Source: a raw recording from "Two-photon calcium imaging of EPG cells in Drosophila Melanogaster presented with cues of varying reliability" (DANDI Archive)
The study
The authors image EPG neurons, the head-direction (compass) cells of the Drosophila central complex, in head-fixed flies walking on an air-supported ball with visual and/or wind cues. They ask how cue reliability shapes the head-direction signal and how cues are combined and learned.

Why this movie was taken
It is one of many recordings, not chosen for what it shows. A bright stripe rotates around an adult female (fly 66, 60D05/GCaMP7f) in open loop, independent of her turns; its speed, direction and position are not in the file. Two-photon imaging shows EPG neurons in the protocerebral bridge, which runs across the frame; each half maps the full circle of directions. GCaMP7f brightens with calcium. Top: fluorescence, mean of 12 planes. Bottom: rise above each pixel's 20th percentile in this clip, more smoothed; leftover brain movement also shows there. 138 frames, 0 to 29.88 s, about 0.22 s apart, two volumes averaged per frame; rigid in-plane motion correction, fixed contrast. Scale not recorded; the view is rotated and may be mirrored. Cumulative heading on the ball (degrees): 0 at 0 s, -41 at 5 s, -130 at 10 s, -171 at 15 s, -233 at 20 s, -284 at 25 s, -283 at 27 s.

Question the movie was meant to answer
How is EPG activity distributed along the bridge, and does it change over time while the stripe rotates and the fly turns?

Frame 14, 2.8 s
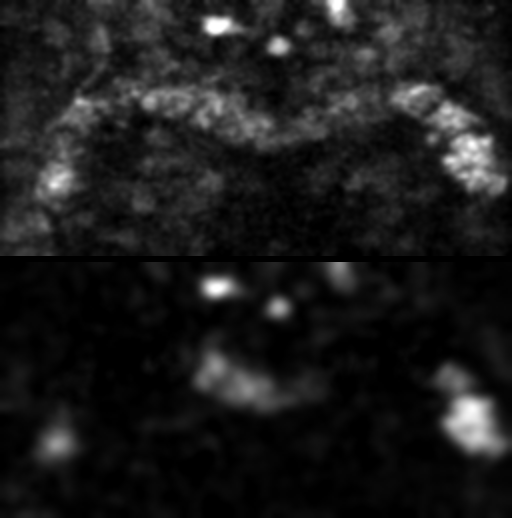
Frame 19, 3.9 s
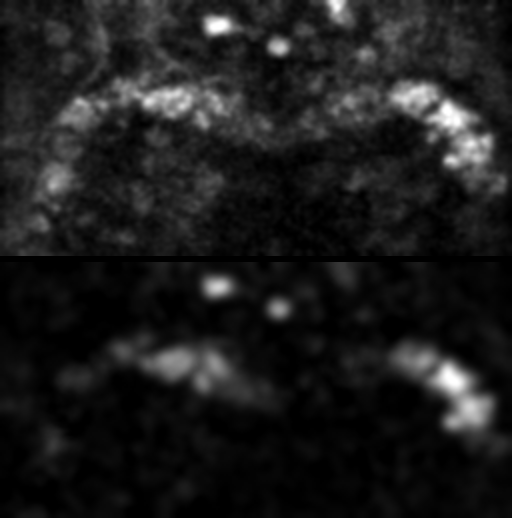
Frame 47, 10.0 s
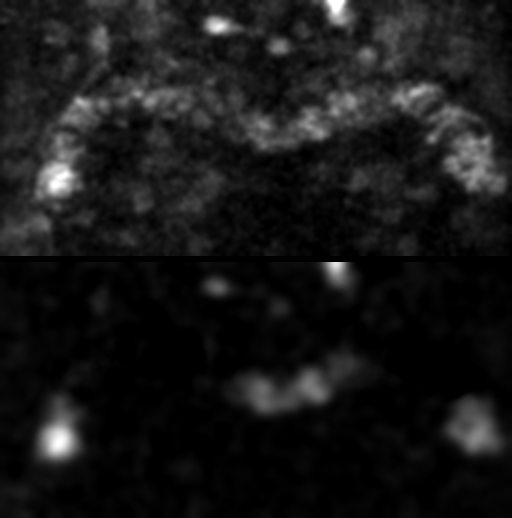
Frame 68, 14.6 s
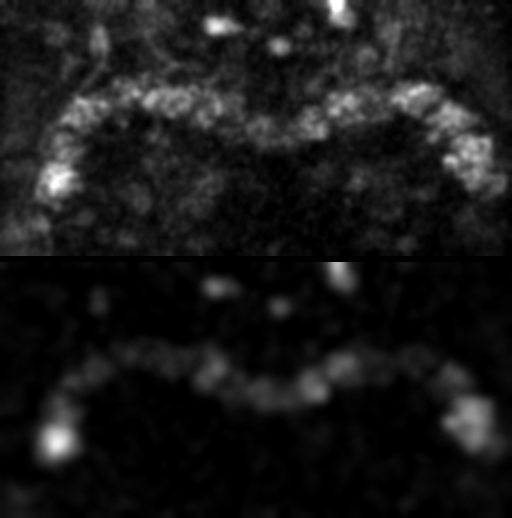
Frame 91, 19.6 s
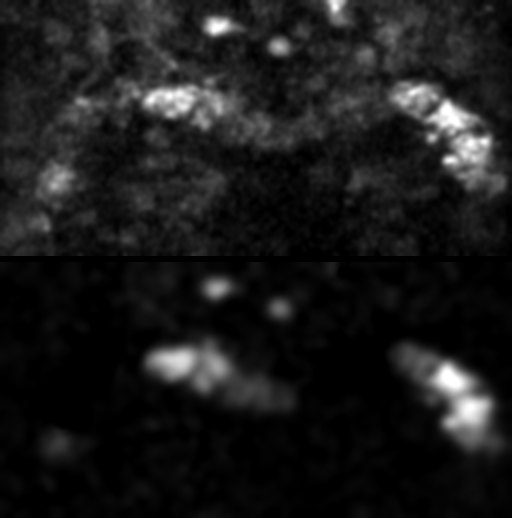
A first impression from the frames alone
Partial entrainment: the bump mostly swings back and forth with the rhythm instead of circling. Seen: several cycles are reversals (mid-half to one lateral end and back at 5-9 s, 12.6-14 s, 16-20.5 s and 20.5-22.2 s). The 8.1-10.0 s sweep continues around most of the circle. A steadily rotating stripe that fully captured the bump should give steady circulation. Inference: this resembles a driven ring attractor near the boundary between swinging and full rotation, where visual pull competes with self-motion input or a fixed bias. Alternatives are a stripe that reverses direction or is hidden for part of its path. This could give a graded measure of visual weight against self-motion weight.

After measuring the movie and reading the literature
Compass bump half-follows a circling stripe
While a bright stripe circled a walking fly, this fly's compass signal kept a stripe-like rhythm but made a clear full turn in at most one of seven cycles, swinging back or stopping part-way in the others.

Two things cannot be tested: where the stripe was and which way it went. What follows is seen in the bump; its cause is inferred.

In fly 66 the compass bump has a 3.85 s rhythm, within about 4% of the 90 deg/s speed listed in Methods. Over 7 cycles it makes at least 0.75 turn in 1, a partial turn in 4 and almost none in 2. The one full turn is ambiguous and shrinks to -0.20 when frames are averaged in pairs. The two unambiguous cycles both have little net turn; 3.8-7.7 s covers 0.77 turn and returns. Power in the two rotation senses is nearly equal, 20% and 14%. Both halves of the bridge decoded alone agree, and shift, saturation and repeated frames are small. Two of the first reader's reversals fail: at 12.6-14 and 20.5-22.2 s the bump passes into an evenly lit bridge and emerges on the far side.

Fly 63, with the same rhythm, makes full turns in 6 of 7 cycles. It is not a perfect control: it swings once, as walking begins, and its early cycles are dim and ambiguous. At rhythms near 1.9 s full turns occur in 0 of 15 cycles (same fly 66), 1 of 15 (fly 62) and 7 of 15 (fly 64). Speed and fly are mixed in this comparison.

For mechanism I held out cycles. Stripe phase alone predicts bump velocity poorly (-0.10). A uniform pull toward the stripe does better (0.14-0.21), and adding uneven or fixed terms does best (0.31-0.36). Uneven terms help in 4 of 5 movies, not in fly 63. So the stripe's effect depends on where the bump is, and the pull is probably not uniform. A simulated uniform pull beats all 28 wrong rates, but narrowly (0.56 against 0.52), and very strong pull scores 0.50. That does not place the fly near a transition. A partly unseen stripe or distorted map remains a serious rival; a reversing stripe is unlikely but open.

Averaging could not produce the clean swings, since pair averaging preserves both them and fly 63's circulation, but it does blur whole-turn counts, especially at 1.9 s.

The paper ran this open-loop series for Extended Data Fig. 7 (bottom), which I could not see; the passages read do not describe swinging. It reports variable visual control of the bump. The nearest opened work, a ring-attractor simulation, already shows loss of following and alternation. What is left is a measured example in a fly, worth following with the stripe log and the full speed series.

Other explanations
1) Stripe partly unseen, or a distorted map, without weak pull (about 25%). For: even the bumps that mostly circulate (flies 63, 64) dwell and jump along an ellipse; uneven terms help in 4 of 5 movies. Against: stripe phase alone predicts held-out velocity poorly (-0.10), though it predicts 27% of bump position (77% in fly 63, 10% in the fast movie of fly 66).
2) The stripe reverses (about 5%). Methods say rotating; fly 63 keeps one sense from 11.6 s to the end. No log, so not excluded.
3) Averaging, sampling or excerpting (about 5% for the swings). Two volumes are averaged per frame, about 18 frames per slow cycle; extra pair averaging keeps the swing and keeps fly 63's turns. It does make net turns uncertain, more so at the 1.9 s rhythm (9 frames per cycle; fly 64's full-turn count is affected). Collapsing 12 planes and display clipping cannot reverse both halves together. The clip is one 30 s recording, so selection cannot be judged.
4) Self-motion alone (about 5%). Heading-only simulation 0.37; regression without visual terms R2 0.04. Heading is known only each second, to 27 s.

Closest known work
Nearest: PMC11365315 (opened): simulated ring attractor that, with a self-motion drive present, fails to follow a fast cue and oscillates between the two signals. Same: loss of following and alternation. Differs: simulation only, about 1 deg/ms, no fly data. What is left as new is the measured, stripe-rate swing in a fly, without its cause.
PMC12321575 (opened): same dataset; individual visual weight, no swing described in the passages read.
PMC5328262 (opened passages): plastic mapping of a 270-degree arena on to the compass; bears on rival 1.
PMC9286743 (opened passages): visual input entrains a ring attractor during learning; no slip in the passages read.
PMC5440168 (opened; open-loop terms gave no match).
PMC5306390 (abstract opening only).

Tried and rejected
Finding stripe direction by regression: rejected, it peaks at the sense opposite to fly 63's circulation, and the simulated fit flips between grids. Unwrapped net turn as the sole statistic: rejected across uniform-bridge frames. Agreement of turning with stripe direction: cannot be run. Precise pull strength: rejected. Fly 63 as a perfect no-swing control: rejected, 1 of 7 cycles swings. Searches for open-loop slip or swinging in the fly bump returned no imaging report among the hits.

